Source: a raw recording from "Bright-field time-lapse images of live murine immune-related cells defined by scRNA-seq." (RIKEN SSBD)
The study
The depositors filmed single live mouse cells in bright field, then isolated each with an automated cell picker and profiled it by single-cell RNA sequencing, which gave its type. One set covers three cell lines (T cell, leukemia, hematopoietic progenitor); another covers primary blood CD4+ T, CD8+ T and B cells.

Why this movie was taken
It is one recording of many in a collection pairing live images with sequencing-defined cell type, and was not chosen for an event. This cell was assigned to the leukemia line; the lines were apparently imaged as a mixture (inferred from the file name). Greyscale transmitted light, 20x objective, one focal plane; brightness is optical contrast and depends on focus, with no fluorescent marker. 30 frames, 1 min apart, 0 to 29 min. Field 32 x 32 µm, 0.08 µm per pixel after 4x enlargement, so fine detail is limited. The crop appears re-centred on the cell, so travel cannot be measured and neighbours or debris may seem to shift. Any other cell is of unknown type. No treatment is recorded; medium, temperature and substrate are unknown.

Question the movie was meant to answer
What do this cell's outline, surface and internal texture look like over 29 min, and do they change or stay the same?

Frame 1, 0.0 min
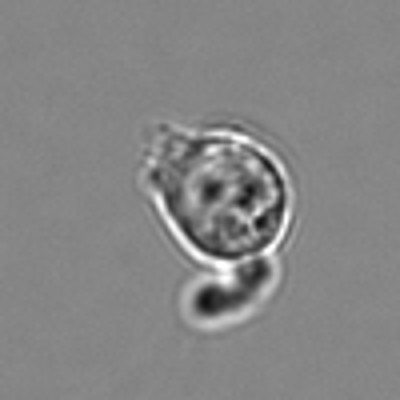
The subject is one live mouse cell, assigned to the leukemia line by its RNA profile. Blood-lineage cells of this kind typically have a large nucleus inside a thin layer of cytoplasm. Beneath the membrane, an actin-myosin cortex holds the cell round under tension, and local actin assembly or weakening of the cortex can push out ruffles, microvilli or blebs. With no label, refractive differences and focus make the contrast, so the recording can test whether outline, surface and interior are stable or remodelled over 29 min, but not which molecules act.

The cell now looks intact and polarised. Its body, about 11 µm across, has a smooth, continuous margin around most of its circumference, while one end carries an irregular, knobbly protrusion. That is probably an actin-rich surface, either a ruffling front or a rear uropod; one frame cannot say which. The interior is coarsely textured, and the dark patches within a rounded central region may be nucleoli in the nucleus, though vesicles could look similar.

Roughly opposite this end, a curved, dense body about 7 µm long touches the cell. It could be a fragment, a small dying cell or an extension of this cell; whether it moves with the cell or changes shape should help decide.

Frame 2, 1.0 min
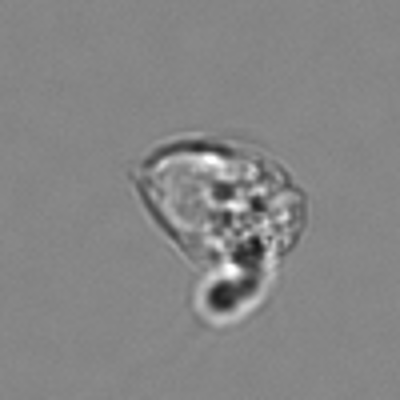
The cell has strongly remodelled its shape within one minute, so the cortex is not simply holding it round. Its knobbly end has become a smooth taper, while the opposite side now carries a broad, thin-edged lobe, probably a bleb or ruffle. Actin-myosin contraction with local protrusion could do this, though the cell may also have rolled between frames. Its bright rim has faded or turned dark while the dense body keeps its halo, so focus drift alone is an unlikely cause; flattening or a change in height is more plausible.

The interior now separates into a pale, smooth, rounded region near the tapered end, possibly the nucleus, and a crowded granular region toward the lobe. This weakens the earlier nucleolus reading, because the darkest patches lie outside the pale region and could be vesicles or granules.

The dense body stays attached, with its near end apparently overlapped by the cell. Adhesion or the start of engulfment is possible. The outline remains largely continuous, giving no clear evidence of lysis.

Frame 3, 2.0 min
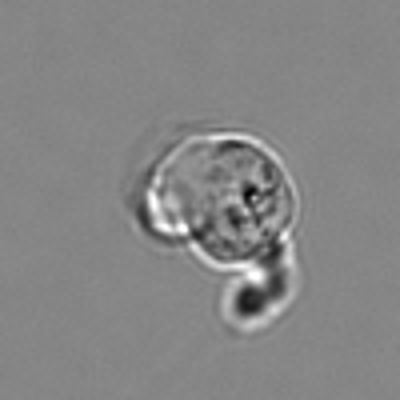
The cell has pulled itself back into a near-round body about 11-12 µm across, so the previous minute's spread shape was reversible. The tapered end and the thin lobe opposite it are both gone, and a smooth, bright rim again follows most of the margin. Renewed actin-myosin tension in the cortex probably drew these extensions in and made the cell taller, though rolling or a focus shift could contribute. Recovery this fast argues further against lysis.

Rounding is incomplete: where the taper was, the cell now bulges beside a shallow notch. This may be a new bleb or the shortened remnant of the taper. The interior keeps its polarity, smooth toward the bulge and granular on the far side, but the pale region's border has faded, so its identity as the nucleus remains tentative.

The dense body has kept its curved form, and more of its neck lies outside the cell. This weakens the engulfment idea. Its edge runs into the cell's margin, which fits firm adhesion or a tail-like extension.

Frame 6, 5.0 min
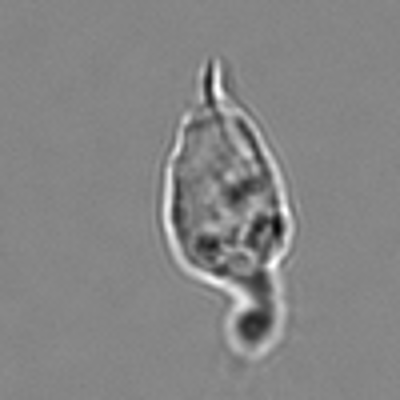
The cell is behaving like a polarised amoeboid cell, repeatedly extending one end while keeping the same rear. It stretched to about 17 µm at 3 min with a broad, thin, pointed front, shortened by 4 min as a faint veil fringed that end, then elongated again by 5 min in a direction turned roughly a quarter-circle. Measured against the fixed background, the rear knob held its place to within about 1 µm until 4 min, then jumped about 7 µm toward the new front within the next minute as the body moved about 11 µm. The rear is therefore anchored only for a time, then lets go and follows. Actin assembly at the front and myosin contraction behind would fit, though neither is visible.

The new front carries a spike about 4 µm long. A dark line continues from it into the body, so it may be a membrane fold or ruffle seen edge-on rather than a filopodium.

The dense body is probably this cell's uropod rather than a fragment or prey: it stays at the granular end, its neck now merges smoothly with the body, and it travelled with the cell. The granules, and a ring that may be a vacuole, gather at its base, while the smoother region, possibly nuclear, lies ahead, an order common in migrating leukocytes.

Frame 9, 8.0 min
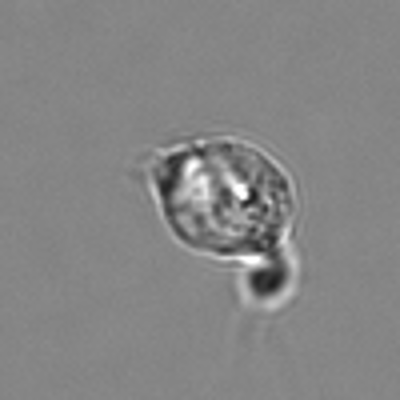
The cell has replaced one front with another while keeping its rear. By 6 min the spike was gone and the front was angular and folded, which supports a membrane fold or ruffle over a stable filopodium. At 7 min that end had become a smooth, rounded lobe set off by a shallow shoulder, possibly a bleb or a refilled pseudopod. By 8 min the lobe had merged into a body about 11 µm across, and a pointed corner with a faint veil faced a new direction, more than 45° away. Local actin assembly at the new site and contraction at the old one could do this, though a rolling body could contribute.

The knob advanced nearly 3 µm more by 6 min, then stayed within about 1 µm of its place, while in the last minute the body fell back about 5 µm and its neck shortened sharply. The body was thus drawn in toward a stationary rear rather than the rear being pulled forward, which strengthens the reading of an adherent uropod. Faint streaks run from it, probably retraction fibres still holding the substrate. Granules remain crowded near its base, but the possible vacuole is no longer distinguishable.

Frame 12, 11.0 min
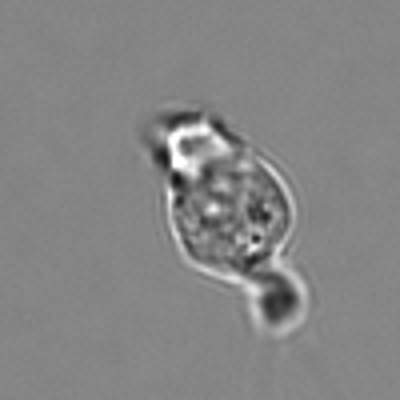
The cell has gone through another extension and retraction, but this time its front stayed on roughly the same side, approximately opposite the knob. By 9 min it had stretched into a smooth, blunt lobe, making the body about 16 µm long. Within the next minute the body shortened to about 11 µm and the front became two narrow projections. These were probably folded sheets left as the lobe withdrew, and by 11 min they had given way to a broad, angular cap. Its strong contrast and blurred fringe suggest a ruffle or fold lifted out of the focal plane. The alternation fits pressure-driven lobes followed by actin-rich folding, although neither mechanism is directly visible.

The neck lengthened as the body rounded, then became shorter and broader by 11 min, so the uropod is elastic but stays continuous with the body. Granules remain near its base. The fan of streaks behind it was clearer at 9–10 min and is now fainter, perhaps through fibre release or a focus change.

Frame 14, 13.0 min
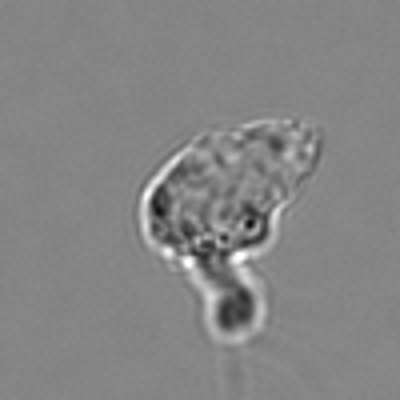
The cell has withdrawn its folded cap and pushed out a new front, turning its axis by roughly 90° while carrying the same rear along. By 12 min the body had rounded to about 11-12 µm, leaving only a small, bright-based nub, probably the last of the cap. A minute later a broad lobe had spread to one side, stretching the body to about 16 µm. Its thin, faint edge contrasts with the bright rim of the rear body, so the front is probably flatter, consistent with actin-driven spreading, though pressure could help fill it. Its direction differs again from the earlier extensions, suggesting a labile front on a persistent rear.

The rear itself moved in this interval. Measured against the fixed background, the knob and body shifted together by about 5.5 µm between 11 and 12 min, and by 13 min the knob had slid about 3 µm further beneath the turning body. Its grip on the substrate probably gave way and re-formed, as rear detachment requires in migrating leukocytes. The uropod's neck emerged as the body rounded and has stayed extended, with a sharp waist where it meets the body. Dark-cored granules crowd this junction, and streaks still run from the knob, so some fibres probably remained attached.

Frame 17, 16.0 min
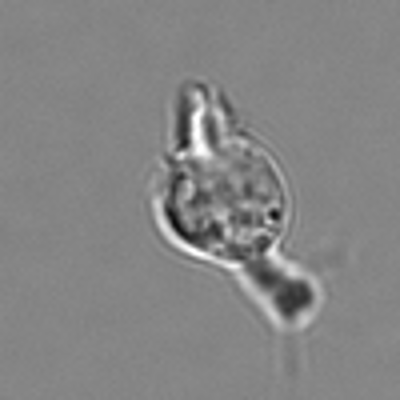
The cell has run another full cycle of front withdrawal, repolarisation and retraction, now switching direction faster than before. By 14 min the side lobe had collapsed into a thin, crumpled veil as the body tightened into an oval. A minute later the cell had stretched to about 16 µm with a wrinkled front pointing more than 90° away, and by 16 min it had rounded to about 10 µm. Two ridge-like projections up to about 6 µm long now stand where that front was folding up. Ridges follow retraction again, as at 10 min, which supports excess membrane and cortex folding as the cell's contents withdraw; fresh actin-driven ruffling is also possible.

The rear has become an anchor again. The uropod bent aside, shortened to a knob as the body stretched, then re-extended its neck, yet from 14 to 16 min the knob stayed within about 1 µm of one place while the body swung about 10 µm around it. The streak below the knob starts at the knob and also keeps its place on the substrate, so a retraction fibre holding the rear is the likely reading and an imaging streak is not. Granules stay toward the rear.

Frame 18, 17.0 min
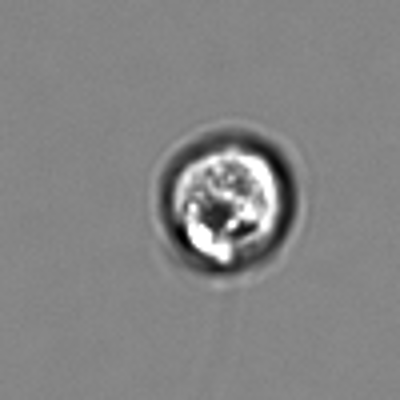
The cell has rounded up directly over its anchored rear, probably standing on its uropod. Within one minute the front ridges and the knob left the outline, and the body moved about 10 µm, so that its centre now lies within about 1 µm of the spot where the knob was at 16 min. The retraction fibre below still runs in from the same place. A dark, rounded patch inside the body sits about 1 µm from the knob's last position and is probably the knob seen through the cell, though granules could look similar. Cortical contraction pulling the body back onto a held rear would do this; the cell has not simply come loose. A nearly circular outline remains, about 11 µm across including its dark border, close to the earlier rounded states.

The edge has reversed from a bright rim to a broad dark ring around a glaring interior, which fits a taller body lifted away from the substrate on its stalk. Because focus has changed with height, the texture cannot be read as new granules or condensation. The margin is continuous and nothing has spilled. The unbroken fibre makes it very unlikely that this is another cell.

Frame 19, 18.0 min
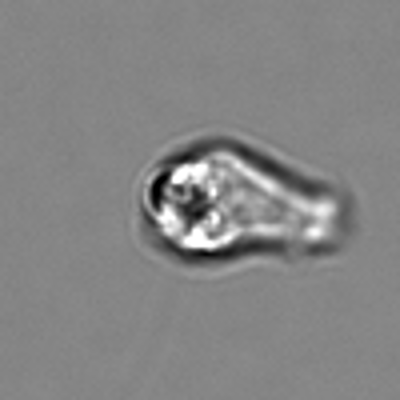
The cell has broken its rounded symmetry within a minute, stretching from about 11 to 17 µm into a pear shape with a smooth-sided, blunt extension. Such rapid, organised reshaping argues strongly against death at 17 min and shows that the rounding was reversible. Contraction around the broad end could drive cytoplasm into a newly protruding front, with actin assembly helping, although neither is visible. The two bright spots at the narrow tip may be small folds or ruffles.

The new front leaves the anchor on the other side. The broad end still covers the place where the rear was held and the retraction fibre still runs to it, while the body's centre has moved about 6 µm away, in roughly the opposite direction to the ridged front of 16 min. The granules and dark patches crowd the broad end and paler, finer-textured cytoplasm fills the taper, so the taper is the probable front. The knob is still not in the outline. A dark patch inside the broad end, near the anchor, is probably the uropod beneath the body; the dark crescent at the margin may be only the cell's edge. The dark border persists, so the cell probably remains raised.

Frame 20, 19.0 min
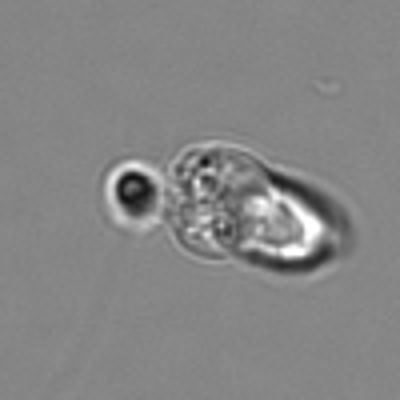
The cell has re-exposed its rear knob and completed a reversal, with its front now on the other side of the anchor. The knob, about 3-4 µm across, sits beside the granule-rich end, less than 1 µm from the dark patch that lay inside the broad end a minute ago. It is also within about 4 µm of where it stood at 16 min, with the same fibre running from it. The body has therefore passed over its own held rear, and its direction from the knob has turned by about 130° in three minutes. This makes it the same cell, with its uropod hidden beneath it at 17-18 min, and makes the taper the front. The neck is not resolved, however, so the join is only inferred.

The taper has become a broad, rounded lobe, and the body is now about 15 µm long. Cytoplasm, and perhaps the nucleus, probably moved forward under cortical contraction.

The two halves now differ optically. The rear has a thin rim with fine granules and small ring-like vesicles, while the front keeps its dark border and glare. A uniform focus shift cannot explain that, so the rear has probably settled or flattened while the front stays at another height. An overlapping second cell is less likely.

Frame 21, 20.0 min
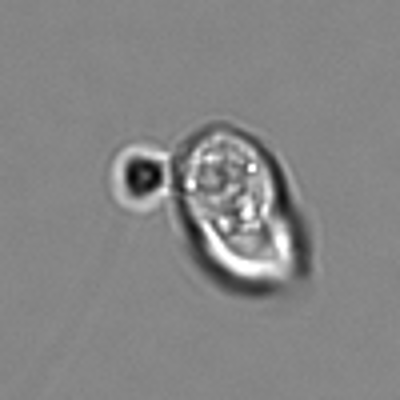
The cell has merged its rear and front compartments into one ovoid and swung its long axis by about 45°, with the knob now on its flank near the granular end. The body is still about 15 µm long, and the shoulders between its halves have largely gone. Contents probably flowed past a relaxing constriction as the cortex redistributed tension; the swing could reflect renewed protrusion on one side or simply pivoting about the knob.

The neck is resolved again as a short bridge that flares toward the body, strengthening the inference that the knob is a connected uropod, though membrane continuity is not proven. Granules fill most of the body, leaving a small, smoother cap at the angular front, so polarity survives.

A dark border now surrounds the rear as well, suggesting that the rear's settling or flattening at 19 min was brief and that it has thickened or lifted again. The new bright spots may be the same granules at a different focus, not new vesicles.

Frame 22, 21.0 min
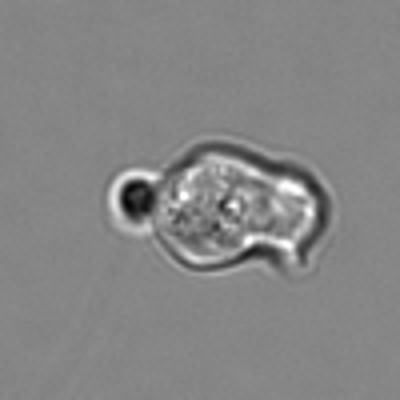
The cell has swung its body back into line with the uropod and re-formed a waist, so the single ovoid at 20 min was only a brief stage. The knob, on the flank a minute ago, again lies opposite the front. The body, about 14 µm long, now has a broad rear and a front lobe roughly 6 µm wide. Local cortical contraction at the waist, pushing cytoplasm into the lobe, would fit, although the deeper notch on one side could instead be a gap between the body and a new protrusion.

A short, forked spur projects from the lobe's flank, roughly toward the previous front. It may be a fold left as that front withdrew, as after earlier retractions, or a fresh ruffle.

The neck has shortened until the knob nearly abuts the body, supporting an elastic uropod. Granules extend through the broad rear toward the waist, while the lobe is smoother. The rear's border has thinned again, suggesting it has partly resettled while the front stays thicker or higher.

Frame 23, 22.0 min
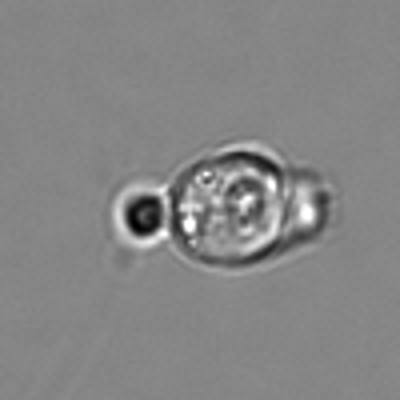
The cell has drawn its contents back out of the front lobe, closing up into a near-round main body about 9-10 µm across with a cap about 4 µm long left at the front. The waist and forked spur are gone, and a rim now runs almost unbroken between body and cap. Cortical contraction probably emptied the lobe, leaving folded membrane and cortex, as after earlier retractions; the cap's uneven, blurred contrast suggests it lies partly out of focus. A bleb beyond the old cortex could look similar, but the lobe was already there and the overall length has fallen.

The uropod persists, joined by a very short, broad bridge. Bright vesicle-like bodies cluster at the rear, including a small ring, so polarity survives. Ahead of them, a rounded, dark-ringed structure about 3-4 µm across has become clearer. It could be a vacuole or part of the nucleus; a dark-and-bright spot there earlier suggests refocusing rather than new formation.

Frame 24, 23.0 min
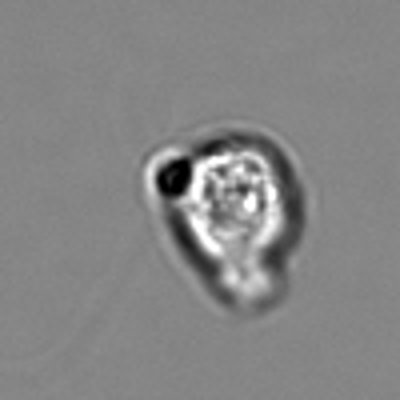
The cell has abandoned its old front and pushed out a new one, turning its front-rear axis by roughly 90° within a minute. The cap is gone, leaving only a broad, blurred border on that side, and a blunt lobe with a shallow shoulder extends in the new direction, taking the body from about 13 to 15 µm long. Cortical contraction around the granular body probably drives cytoplasm into a weaker or actin-rich site, as in earlier cycles, although the old cap may have slid or pivoted round rather than being replaced.

The uropod now sits on the flank of the granular end, pressed against the body with its neck unresolved, much as the body swung past it at 20 min. Granules stay out of the smoother lobe, so polarity survives the turn.

The thick dark border has returned around most of the body, suggesting it has lifted or thickened again. The dark-ringed structure is no longer distinct at this changed focus, so its identity as vacuole or nucleus stays open.

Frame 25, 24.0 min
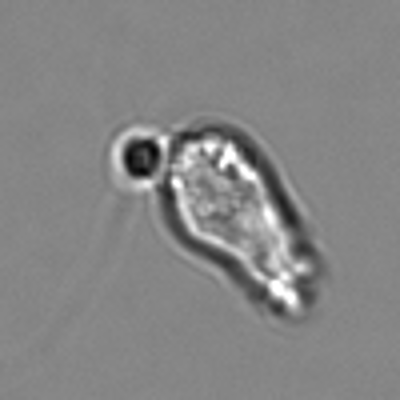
The cell has kept the front it made at 23 min and driven it further, stretching from about 15 to 18 µm and turning only some 30°. Cytoplasm has probably flowed into the lobe under cortical contraction: the body is narrower and tapers without a constriction, and its fine, even texture now reaches almost to the tip. The tip has changed from a blunt lobe into a small forked cluster of bright folds, so folding can accompany extension as well as retraction. That fits actin-driven ruffling here better than passive crumpling.

Coarse bright granules remain crowded at the rear, so polarity holds. The knob has become round and stands just off the body. It moved less than 1 µm over the last minute, and the pair of fibres that has run from it since 19 min has kept its place on the substrate, so the body is swinging and stretching away from a held rear. The body's dark border, however, appears to run unbroken between knob and body, and no neck is resolved. A thin tether is possible; a fragment stuck to the substrate fits less well, because the knob travelled with the cell at 5 and 12 min.

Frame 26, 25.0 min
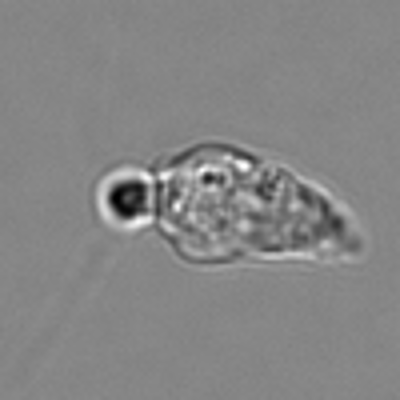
The cell has settled into an elongated, head-to-tail shape, keeping its length at about 17 µm while swinging its axis roughly 40° into line with the knob. The forked folds at the tip have given way to a smooth, tapering front, so the ruffles were probably absorbed or flattened as the front spread. The thick border has thinned around the rear and given way to a bright edge along the front, which suggests that the body has lowered or flattened, the front probably most, although focus contributes.

The knob is joined again by a short, broad bridge flaring into the body, so the doubt raised at 24 min now weakens and a uropod is again more likely. A dark line crosses the junction, however, and could be a tight constriction or a contact between separate bodies. Streaks still trail from the knob, fitting an anchored rear.

Dark-cored vesicles remain toward the rear, but coarse texture now reaches well into the front. Granules may have moved forward with the cytoplasm, or flattening may simply have revealed them.

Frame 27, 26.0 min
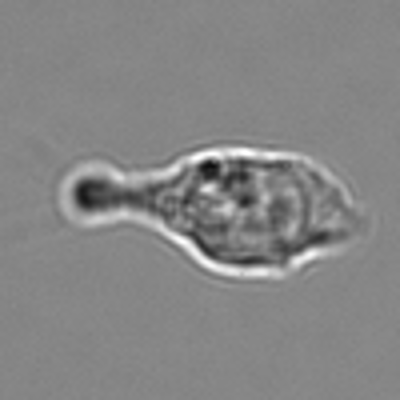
The cell has broken away from the place where it was held and run forward, dragging its rear behind it. Measured against the fixed background, the body moved about 14 µm and the knob about 12 µm in the same direction within one minute, after the knob had kept to a patch about 3 µm across since 19 min. The rear adhesion probably gave way under the pull of the extending body, perhaps with rear contraction, though fluid movement could also have helped to push the cell. Two streaks now fan back toward the old site in a narrower V than before, as fibres still fixed at their far ends would.

Because the body gained slightly on the knob, the rear has stretched into a tapered neck about 4-5 µm long, and cell and knob together span about 23 µm, up from about 20. The dark line that crossed the junction at 25 min is gone. One bright rim runs unbroken from body to knob, and the neck's dark interior widens smoothly into the cytoplasm. With the shared movement, this strongly supports a uropod over an adherent fragment.

Small ring-like vesicles sit in the funnel at the neck's base and dark granules stay in the rear half, so polarity holds. Ahead, a curved line separates the granular body from a paler, thin-edged front; it could be a nuclear edge or a cortical fold. The bright rim has returned, as in the early minutes, so height or focus has changed too.

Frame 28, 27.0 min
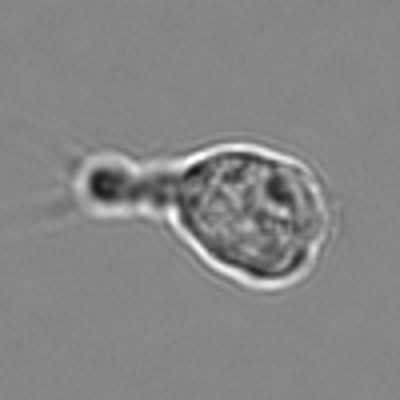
The cell has brought its rear up while its front stalled, shortening overall from about 23 to 20 µm. Measured against the fixed background, the knob advanced about 3.5 µm while the leading edge stayed within about 0.5 µm of its place, so the shortening comes mainly from the rear. Contraction along the body would draw the uropod forward like this; in T cells, Rho signalling is needed for rear detachment (PMC2808253), but nothing here reports it. The tapered, thin-edged tip has meanwhile become a blunt end on a body about 11-12 µm across. Curved lines just inside the front may be folds of cortex, as after earlier retractions.

The funnel at the rear is now a narrow neck about 3 µm long that meets the rounded body at an abrupt shoulder. Cytoplasm has probably moved from the funnel into the body as the rear closed up. The fan of streaks behind the knob is clearer, which again favours retraction fibres.

The interior has rearranged too. A dark patch paired with a bright spot, near the rear at 26 min, has a similar-looking counterpart close to the front. If it is the same organelle, it moved about 5 µm by flow or body rolling; otherwise refocusing revealed another. Granule position is therefore a weaker guide to polarity here than the uropod.

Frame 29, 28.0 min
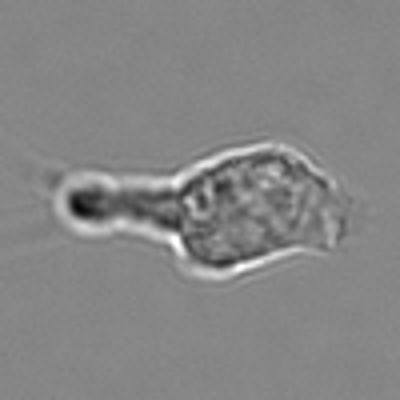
The cell has extended its front again without turning while its rear stays attached, lengthening from about 20 to 23-24 µm overall. This time the new front follows the old axis, so direction can persist between cycles. The blunt end has become a taper whose bright rim fades into a thin, ragged edge with a small fold, consistent with a flat, actin-rich ruffle, as at 26 min.

The uropod's neck has grown from about 3 to 5-6 µm without obviously thinning. Passive stretching alone should narrow it, so membrane and cytoplasm probably also fed in from the body. Its smooth, continuous sides and the streaks beyond the knob still fit an anchored rear under tension. An arc crosses the neck's mouth, perhaps a cortical fold or organelle boundary.

A bright-edged vesicle cluster sits at the neck's base, while the front's dark-and-bright pair is no longer distinct. Refocusing could explain both, making the 5 µm organelle movement suggested at 27 min uncertain.

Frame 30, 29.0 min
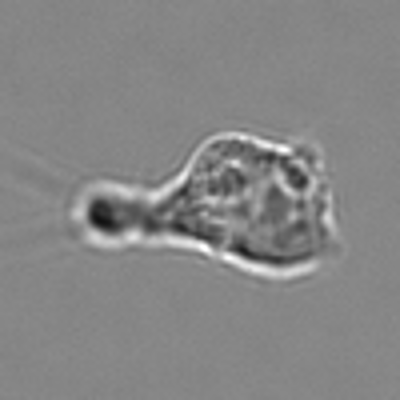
The cell has brought its rear forward again while its front broadened, shortening overall from about 23-24 to 21-22 µm. Measured against the fixed background, the knob advanced about 3 µm and the body about 2 µm, while the leading edge gained less than 1 µm. Since 27 min the cell has therefore moved in alternating steps, front first with the rear held, then rear catching up, all in one direction. The tapered tip is now a blunt, ragged edge roughly 9 µm wide, suggesting that protrusion spread sideways or that the tip folded back.

At the rear, the abrupt shoulder and the arc across the neck's mouth have given way to a funnel, with granular texture reaching into it. As the rear closed up, either cytoplasm entered the neck or the neck's base was drawn into the body, so the arc was more likely a transient cortical fold than a fixed boundary. The streaks beyond the knob are clearer, fitting retraction fibres under tension.

A dark oval with a bright rim, probably a vacuole or large vesicle, has become distinct near the front; refocusing could reveal it.

Over 29 min, then, outline and front kept changing, interior texture shifted partly with focus, and the uropod was the most persistent structure, hidden only at 17-18 min, although its grip on the substrate was repeatedly lost and regained.

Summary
The cell behaves as a polarised amoeboid cell: it repeatedly makes and withdraws a front while keeping a persistent rear knob, probably a uropod. In other leukocytes, actin assembly pushes the front and actin-myosin contraction retracts the rear (PMC7073024); that probably applies here, but neither is visible. Body length cycled between about 10 and 18 µm, and folds often appeared as fronts withdrew, probably from excess membrane and cortex. Faint fixed background texture shows how the cell travelled. The knob held its place for minutes (0–4, 6–10, 14–16 and 28 min, and within about 3 µm from 19 to 25 min) while the body swung and stretched around it, then stepped forward with the cell: about 7 µm by 5 min, 5.5 µm by 12 min and 12 µm by 26 min. At 17 min the cell rounded directly over its anchored rear, hiding the knob, and by 19 min had come out on the other side, a turn of about 130°. This was neither death nor detachment. From 26 min a continuous neck joined knob to body, and the cell kept one direction, rear and front advancing in turn. Streaks from the knob kept their place on the substrate and are probably retraction fibres. Granules mostly stayed toward the rear.

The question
The movie answers the question partly. The outline clearly changes: the cell is near-round with a knobbly end at 0 min, capped at 11 min, two-lobed at 19 min, tapered at 24 min and necked at 29 min. The surface also changes, alternating between smooth margins, as around most of the body at 0 min, and folded or ragged fronts at 11, 24 and 29 min. The rear knob is the most stable feature, although it is hidden at 17–18 min. Interior texture is answered least well. Rear granules recur, but the apparent coarseness shifts with height or focus, and the nucleus and vacuoles cannot be identified securely. No frame clearly shows lysis. Three other cells of this line stayed compact without a knob, so this behaviour need not typify the line; in cultured human chronic leukemia cells, too, only a portion (10–38%) polarised spontaneously (PMC7010256).

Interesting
1. The rear is an intermittent anchor. It persists while the front turns, lets the body pass right over it at 17–19 min, and releases in sudden steps. Confidence is high for the pattern and moderate for adhesion as its cause. In T lymphocytes, the integrin VLA-4 is more adhesive at the rear and LFA-1 at the front (PMC8058417). Filming with ezrin and actin reporters, with VLA-4 blocked or ROCK inhibited, would test whether a rear integrin holds and contraction releases it.

2. The border switches between bright and dark, and at 19 min the two halves differ. It was mostly dark from 17 to 24 min, while the cell stayed tethered near one spot, and bright again at 26 min when it broke away. The body may be raised off the substrate while tethered and regain traction when it settles. Confidence is moderate for the height change and low for the link, because the early anchored periods had bright rims. Z-stacks with interference reflection imaging of contacts would test it.

3. The neck lengthened at 28 min without obvious thinning as the front advanced about 3 µm on a stationary knob, then became a funnel with granular texture at 29 min as the rear caught up. Membrane and cytoplasm may move between body and uropod during each step. Confidence is low to moderate at one frame per minute. Faster imaging of membrane and cytoplasmic dyes, plus photobleaching across the neck, would test exchange and confirm continuity.

